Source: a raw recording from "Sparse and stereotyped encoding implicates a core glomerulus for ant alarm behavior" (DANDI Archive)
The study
The authors image odour-evoked calcium signals in the antennal lobe, the brain's first smell centre, of living clonal raider ants (Ooceraea biroi), and ask how alarm pheromones are represented across its glomeruli and how alike this is between individuals.

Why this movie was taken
It is one of many recordings, each with one odour (alarm pheromone, general odorant or paraffin oil control), and belongs to the unilateral alarm pheromone set. A worker aged 92-99 adult days (ObirOrco-QF2, 15xQUAS-GCaMP6s, ie1-DsRed) received 48% 6-methyl-5-hepten-2-one from 2.3 to 7.3 s. GCaMP6s in olfactory sensory neuron axons brightens as calcium rises. Right antennal lobe; up is lateral, right is anterior, though the picture may be rotated or mirrored. Left panel: fluorescence, dim planes brightened. Right panel: rise over the first two volumes, black 0% or less to white +240%; falls are not shown. Two-photon maximum projection of 8 of 33 planes, 15 µm apart, 35-140 µm deep, so depth is lost and activity between planes can be missed. 40 volumes, about 1.2 s apart, 0-47.18 s; 0.385 µm per pixel. Sideways shifts were corrected, but not bleaching or depth drift; movement can cause speckle, patches or bright edges at right.

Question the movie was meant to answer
Does fluorescence in the antennal lobe change around the odour pulse, and if so where, when and for how long?

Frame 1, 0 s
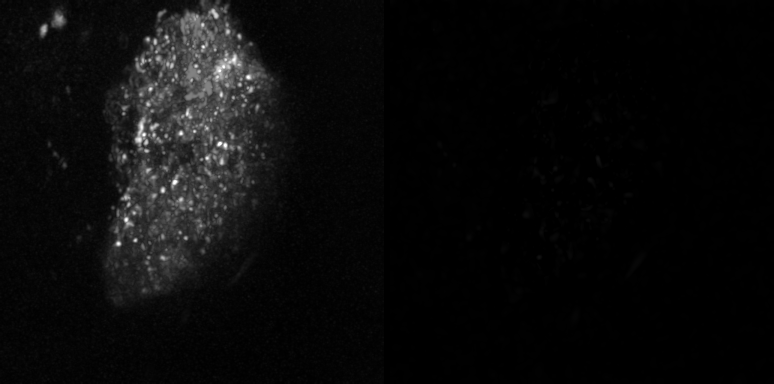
The antennal lobe is waiting for the odour, its olfactory sensory neurons showing only resting calcium. Their cell bodies lie in the antenna; their axons enter the lobe and end in glomeruli, small knots of neuropil where they synapse onto projection neurons and local interneurons. In insects generally, neurons with the same odorant receptor converge on the same glomerulus, so an odour's identity becomes a pattern of active glomeruli; this ant has roughly 500. GCaMP6s is made only in neurons expressing Orco, the co-receptor that odorant receptors need, so the signal reports sensory input to the lobe, not the output of unlabelled projection neurons.

When 6-methyl-5-hepten-2-one, an alarm pheromone, binds its receptors, spikes should reach the axon terminals and open calcium channels there. The experiment asks whether this recruits few glomeruli or many.

At 0 s, more than two seconds before the pulse, resting GCaMP6s outlines the lobe as a dense axonal neuropil studded with bright points, probably axon swellings or indicator aggregates, while individual glomeruli are hard to separate in projection. The near-empty change map shows no glomerulus-sized rise, though this volume helps define the baseline, so a small value is expected.

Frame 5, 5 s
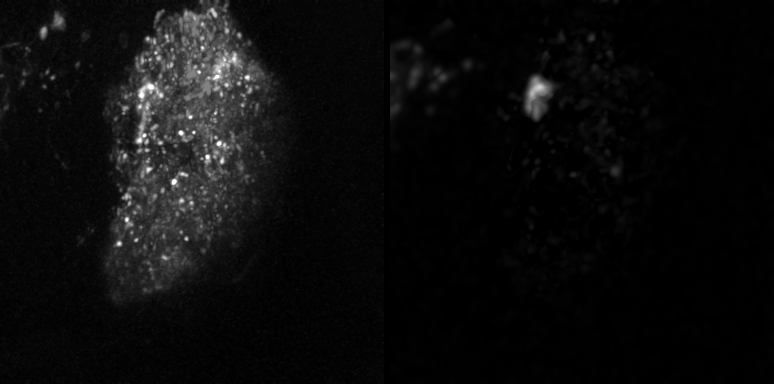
The olfactory sensory neurons have begun answering the alarm pheromone, and so far strongly in one place. A compact, glomerulus-sized patch at the lobe's posterior-lateral margin brightens sharply in GCaMP6s, so calcium has probably risen together in many axon terminals sharing a receptor. It could also be two touching glomeruli, since depth is lost here.

The pulse began at 2.3 s, yet this site was only faint at about 4 s and surged by 5 s. Odour travel to the antenna, spike build-up and slow GCaMP6s probably all contribute to the lag. Weaker patches elsewhere at 4 s had mostly faded by 5 s, so they look like speckle or movement rather than sustained responses.

Small points outside the lobe, appearing by 4 s and persisting, may be other labelled processes, or tissue shifting into focus. Most of the lobe stays near baseline, suggesting sparse input, although glomeruli between planes could be missed.

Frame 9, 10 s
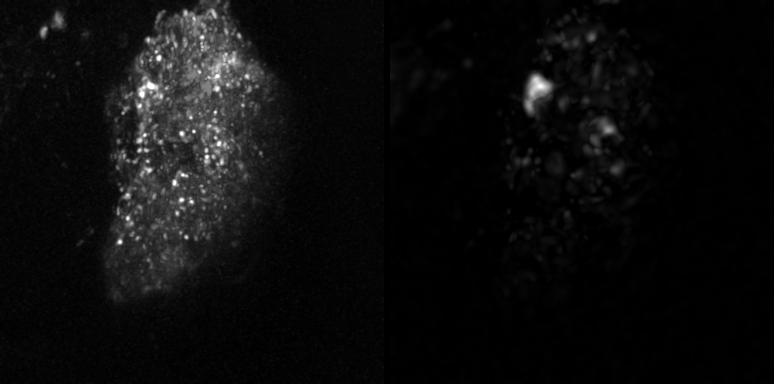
The olfactory sensory neurons keep calcium high at the posterior-lateral site to the end of the pulse and beyond it. GCaMP6s there peaks near +155% at 6 s, dips to about +110% at 7 s and is back near +150% at 10 s, over two seconds after odour offset. Slow GCaMP6s decay alone could explain part of this; lingering odour, continued firing or slow calcium clearance may add to it.

The strong response stays confined to about one glomerulus. By 10 s its medial part has dimmed relative to its lateral part, just as the resting axonal points shift, so a small change in depth is more likely than two adjoining glomeruli with different time courses. A much smaller spot at the anterior margin of the lobe follows a similar course, from 5 s to a peak of roughly +50% at 6 s and then slowly down, and may be a second, weakly driven glomerulus. Another weak spot just anterior to the main site recurs from 6 s.

A patchy signal in the anterior-central lobe is faint, at about +20%, by 7-8 s, around odour offset, and jumps to +60% at 10 s. The jump coincides with the shift of the resting points, but the faint beginning came while they were nearly still, so a late, slow response is as plausible as movement. The points outside the lobe have faded to about a third of their 5 s level, so their rise was transient, its cause still unclear.

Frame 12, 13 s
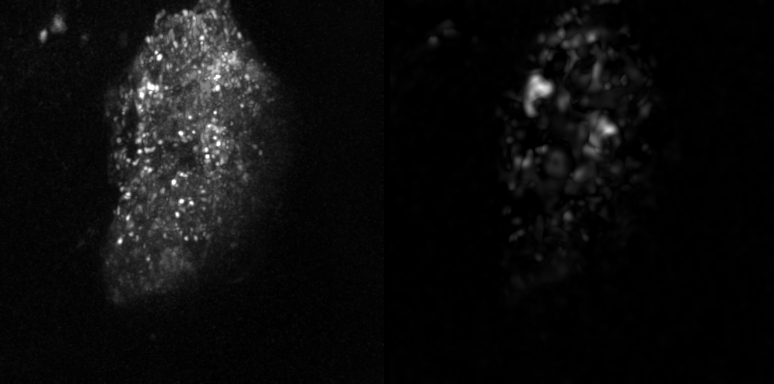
The olfactory sensory neurons at the posterior-lateral site still hold raised calcium almost six seconds after odour offset, with only slight dimming since 10 s. Each new volume makes slow GCaMP6s decay a less complete explanation, so residual odour or continued firing probably contributes. Its hooked shape, with the medial part dim, has held for several volumes, so it is not flicker.

The anterior-central signal grows by about half, from +60% at 10 s to +90-100% at 12-13 s, and broadens. That rules out a one-volume twitch and could be slowly building calcium in another glomerulus, but a lasting shift of the tissue could contribute. Weak rises now build across much of the lobe, including the spot anterior to the main site and a faint ring of glomerular size in the centre. In some insects sensory axons end mostly in a glomerulus's outer rim, so the ring could be weak input or merely a glomerulus changing depth.

Because the resting axonal points move progressively away from their starting pattern, and fine speckle rises with them, slow drift is the likelier cause of the widespread change than late recruitment of many glomeruli.

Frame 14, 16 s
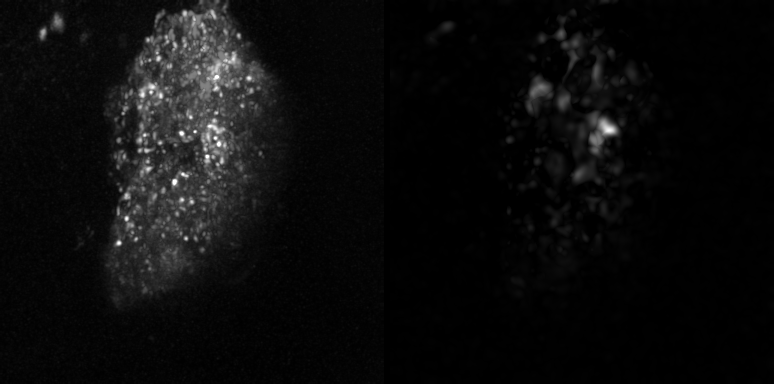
The olfactory sensory neurons at the posterior-lateral site have probably begun clearing their calcium, but not as abruptly as it looks. GCaMP6s there stays near +130% through 15 s, more than seven seconds after odour offset, then halves to about +63% within one volume. Calcium extrusion and indicator unbinding usually give a smoother decay. The resting axonal bright points rearrange at the same step, back toward their pattern at 6-10 s, and many small rises along the posterior edge vanish, so the lobe has moved part of the way back to its earlier depth. At that depth the site read +110-155% earlier, so the loss since then is probably real, while the slow drift of the preceding volumes had partly hidden it. The hook also fills out again, which suggests that its shape depended on depth.

The anterior-central signal peaks near +145% at 15 s, then falls to about +112%, and is now the strongest, though more compact. At 8 s, with the resting points in a similar arrangement, it was only near +25%. That gain at a matching depth favours slowly rising calcium in another group of axons over simple displacement, although a local shift remains possible. The weak spot just anterior to the main site persists, while the central ring fades.

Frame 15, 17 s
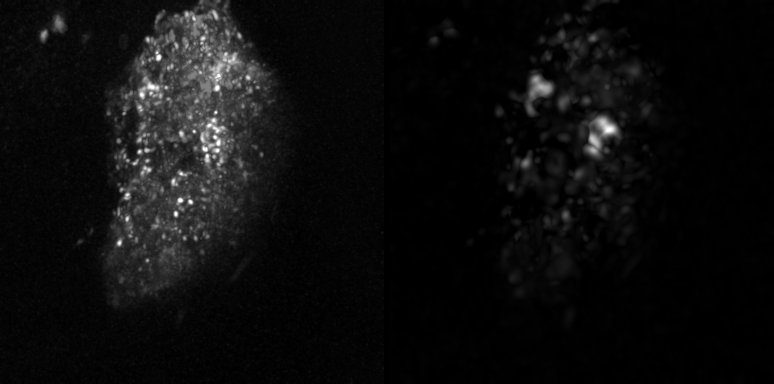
The olfactory sensory neurons at the posterior-lateral site have not fully cleared their calcium: GCaMP6s there partly rebounds to about +100% and regains its hooked outline nearly ten seconds after odour offset. The resting axonal points return to their 12-15 s arrangement in the same step, so the lobe has drifted out again and the rebound is mostly a change of depth, not new input. Elongated rises in the lateral lobe at 16 s fade as the site returns, and small rises along the posterior edge reappear.

At this depth the site is still about a fifth dimmer than at 15 s, which fits gradual clearance. Its reading depends on tissue position as well as calcium, so the decay cannot be timed finely while the tissue moves. Residual odour or continued firing could sustain what remains.

The anterior-central signal re-expands into a patchy, hollow shape near +130%. Part of this step is probably movement too, but the signal had stayed strong at 16 s, when the lobe lay nearer its starting depth. The weak spot anterior to the main site persists almost unchanged.

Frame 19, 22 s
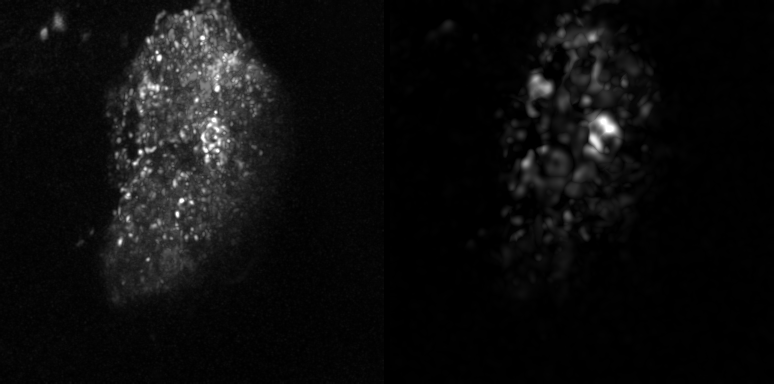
The olfactory sensory neurons at the posterior-lateral site now seem to be losing calcium gradually. GCaMP6s there holds near +112% through 19 s, then dims to about +90% by 22 s while keeping its hooked shape. Unlike the earlier sudden drop, this gentle fall occurs while neighbouring structures stay nearly fixed, so slow calcium clearance is plausible, though bleaching or drift could contribute. Calcium still appears raised almost fifteen seconds after odour offset.

The rest of the lobe changes mainly at 18 s: the central ring returns, followed by rounded patches beside it, and elongated rises reappear in the lateral lobe. These then persist. The rounded shapes suggest whole glomeruli and the strips perhaps axon bundles or glomerular borders. Their abrupt joint return, long after the pulse, fits a new resting depth better than fresh sensory input.

The anterior-central signal strengthens from about +155% at 18 s to +170% at 22 s around its dark core, although the resting points are by then nearly still. A separate group of terminals, perhaps ending around the rim of one glomerulus, may therefore hold calcium on a slower schedule than the main site. Not decaying in step does not by itself make the signal an artefact, although its starting depth is no longer in view for comparison.

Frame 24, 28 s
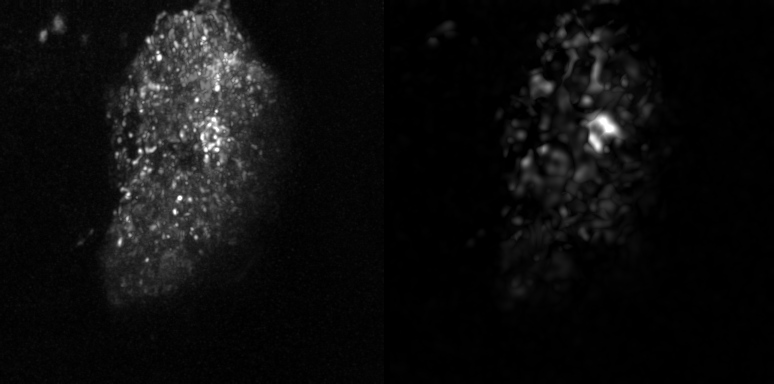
The olfactory sensory neurons at the posterior-lateral site keep losing calcium, slowly and unevenly. GCaMP6s there falls to about +66% at 23 s, recovers to +79% at 25 s and reaches +51% at 28 s, with the medial tail of the hook fading into the background. The site still stands above baseline roughly twenty seconds after odour offset, far longer than GCaMP6s usually needs to decay after brief activity in other neurons. Lingering odour, slow receptor shut-off or weak continued firing could each keep these terminals loaded; this movie cannot separate them.

The lobe has not settled. The resting axonal points jump at 23 s and alternate between two arrangements, one at 23-24 and 27-28 s and another at 22 and 25 s, and the main site is dimmer in the first. Part of the unevenness is therefore tissue position, and only the downward trend across both arrangements is likely to be recovery.

The anterior-central signal stays near +175-190% throughout, with only small changes in its outline. It shows no decay, which could mean calcium held in a second group of terminals or a lasting local displacement.

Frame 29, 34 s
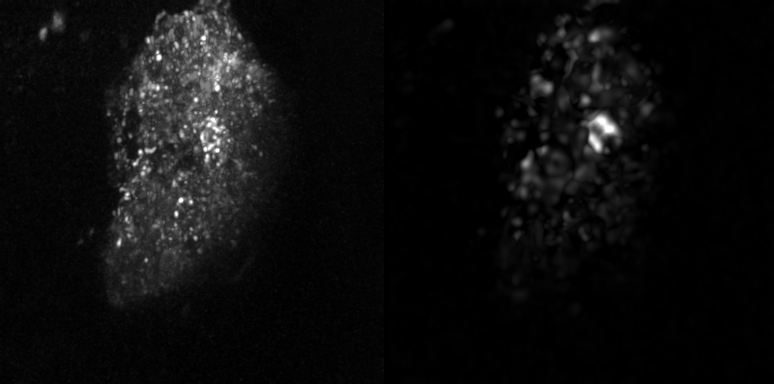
The olfactory sensory neurons at the posterior-lateral site are still recovering. GCaMP6s there reads about +70% at 29-30 s, once the tissue leaves its 28 s position, then falls steadily to +49% by 33-34 s. The resting axonal points stay unusually steady over these volumes, so this is one of the clearer stretches of probable calcium clearance. The 28 s low was partly positional, which is why the level now looks unchanged from then.

Calcium still appears raised nearly twenty-seven seconds after odour offset. A small leftover of odour or weak continued firing could slow clearance in these terminals, but a lasting change in tissue position since the baseline volumes would also leave a steady residue, so not all of the remaining rise need be calcium.

The central ring declines only slightly, while an anterior lateral strip dims sharply in the last volume alone, which fits a slight tissue shift at 34 s. A new small rise near the lateral tip, from 29 s onward, is probably a bright axonal point shifting into focus. The anterior-central signal remains near +170% around its dark core, flat while the main site falls.

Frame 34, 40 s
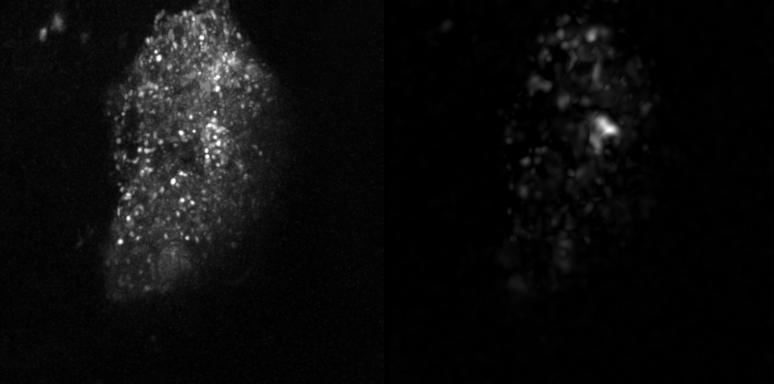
The olfactory sensory neurons at the posterior-lateral site show little further recovery until 39 s, when GCaMP6s wavers around +40-50%, more than thirty seconds after odour offset. A small sustained calcium load or a lasting offset in tissue position could still explain this residue.

At 40 s the lobe shifts back toward its starting depth. Within one volume the site dims to about +25%, the central ring and neighbouring patches nearly vanish, and the resting axonal points return to their arrangement of 11-13 s. The lockstep means the step itself is movement and not sudden calcium clearance. The comparison is still informative: at 11-13 s, in much the same position, the site read above +140%. Most of its calcium rise has therefore probably cleared since then.

The anterior-central signal loses its medial limb and dark core in the same step, becoming compact as it did around 16 s, so its shape and part of its size depend on depth. Yet it remains near +130%, against +65-100% at 11-13 s. Displaced bright axons alone would have returned to their earlier level, so a slow, lasting calcium rise in a second group of terminals is now the better reading, although it is not proved.

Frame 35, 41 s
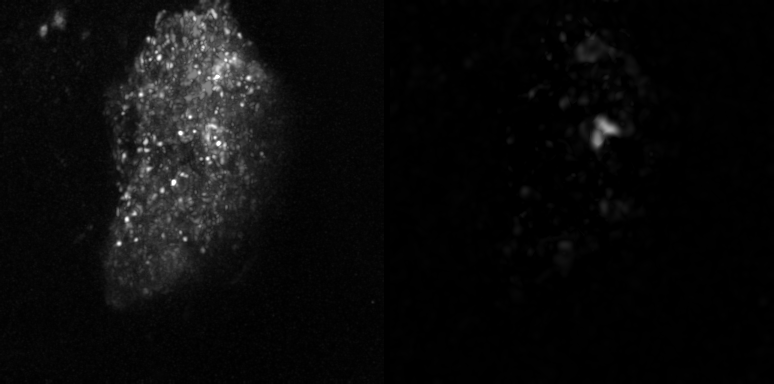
The olfactory sensory neurons at the posterior-lateral site have essentially recovered: their GCaMP6s rise is only about +6% at 41 s, about 34 seconds after odour offset, and fluorescence there is close to its pre-odour level. The resting axonal points have moved further along the 40 s path and again resemble their arrangement in the first eight seconds. In that position the same site read +110-155% during and just after the pulse, so the terminals have not simply left the sampled planes. The step at 40-41 s is movement, but what it uncovers is cleared calcium. It also means that part of the weak residue seen before 40 s was an effect of depth, so the exact time of recovery stays unknown.

Most fine rises, the central ring and the lateral strips vanish in the same step, which supports drift as their cause.

The anterior-central signal survives near +85% as two compact lobes, its lateral part dimmer and its medial part brighter. With the lobe in a similar position it was below +25% up to 8 s. A lasting calcium rise in a second group of axons explains this more simply than displacement, although a local distortion of the tissue is not excluded. A faint, rounded patch near the lateral tip is probably a glomerulus changing depth.

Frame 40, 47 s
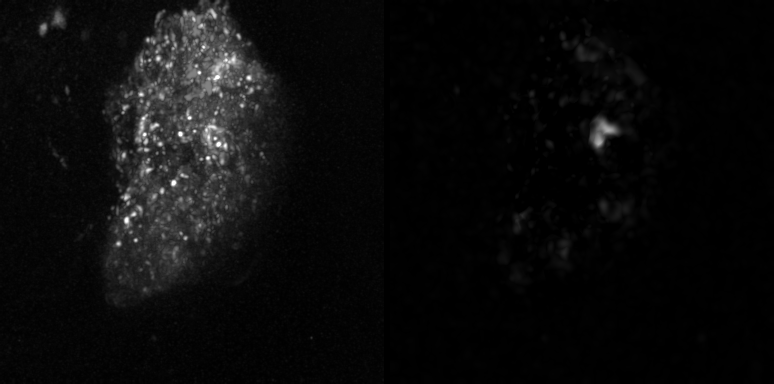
The olfactory sensory neurons at the posterior-lateral site show no recognisable calcium rise by the end of the movie, about forty seconds after odour offset. GCaMP6s stays within about +1 to +12% of baseline from 42 s, and the hooked outline does not return. Labelled processes beyond the posterior edge, visible before the odour, reappear at 42 s, and a column of axonal points inside that edge sharpens from 44-45 s as it was at the start. The lobe is therefore near its starting depth, and the missing signal is best read as calcium clearance.

The anterior-central signal stays bright and compact, between about +55 and +90%, although its surroundings again resemble their pre-odour state. It neither fades clearly nor renews itself, which fits a long-lasting calcium rise in a second group of terminals. Faint lateral patches and fine rises come and go with the shifting points and do not look like a new response.

Overall, the best-supported response is sparse: one posterior-lateral site, perhaps one or two glomeruli, activated during the pulse, raised well beyond it and recovered by about 41 s. A slower anterior-central glomerulus is a probable second site. Movement leaves the exact durations uncertain, and without the control recording the odour's specific role cannot be proved here.

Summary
Olfactory sensory neurons carry odour information from the antenna into antennal lobe glomeruli, where GCaMP6s in their axons reports calcium entry. At 0 s the lobe showed only resting signal. After 6-methyl-5-hepten-2-one began at 2.3 s, one posterior-lateral patch, probably one or two glomeruli, was faint at about 4 s and rose above +120% by 5 s. It stayed strong past odour offset at 7.3 s, then declined unevenly from about 15 s to a weak residue at 39 s. A weak spot at the anterior margin rose and fell with it. An anterior-central signal was faint at 7-8 s, grew from 10 s to about +170-190%, and lasted to the end.

The lobe drifted from its starting depth from about 10 s, came partly back at 16 s, drifted out again, and returned near its start at 40-41 s. The central ring, strips and fine rises followed these movements. At 16 s the posterior-lateral site was about half as strong as when the tissue lay in a similar position at 6-10 s; at 41 s it was near baseline. Its recovery is therefore probably real.

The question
Yes, in part. Fluorescence changes around the pulse: a posterior-lateral site brightens at 4-5 s, outlasts the odour, has probably lost about half its rise by 16 s and has recovered by 41 s. Most of the lobe stays near baseline once movement is allowed for. The anterior-central site is a probable second, slower response: at matching tissue positions it is several times stronger at 16 s and after 41 s than at 5-8 s. Movement blurs the timing between 16 and 40 s. In a repeat of this odour in the same ant, a posterior-lateral site also brightened at 4-6 s and had fallen below half its peak by 13-16 s. In another ant, a hollow anterior-central site built from about 8 s and persisted. Whether these are the same glomeruli was not established. Missed planes and the lack of a paraffin oil control leave the number of responding glomeruli and odour specificity unproved; 4-methyl-3-hexanol also brightened a posterior-lateral site in this ant.

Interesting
1. The posterior-lateral terminals hold calcium well beyond odour offset. In flies, some sensory axons also show prolonged calcium responses after the odour [PMC5960692]. Lingering odour, slow receptor shut-off or continued firing could sustain it, perhaps prolonging an alarm signal. I am fairly sure that it outlasts the pulse, but the last weak stretch before 40 s may be partly depth. Measuring odour with a photoionisation detector, recording antennal spikes and adding a calcium-independent reference label would separate these causes.

2. The anterior-central site starts late, builds for over ten seconds and survives when the lobe again resembles its baseline. This could be a glomerulus whose neurons respond slowly or keep firing; its hollow shape would suit axons ending around the rim. Confidence is moderate, because a local distortion could still contribute. Repeated odour and paraffin oil trials in the same ant, with volumetric motion correction, would test it.

3. The response is sparse: one strong early site, one slower site and perhaps a weak one. Other work found that this ant's own alarm compounds, 4-methyl-3-heptanone and 4-methyl-3-heptanol [PMC9941220], likewise activate only a few of its roughly 500 glomeruli [PMC11265976]. Sparse coding may let a few glomeruli trigger alarm. Confidence is low for the exact count, since only 8 of 33 planes are shown. Analysing all planes over repeated trials, with a dose series, would settle it.

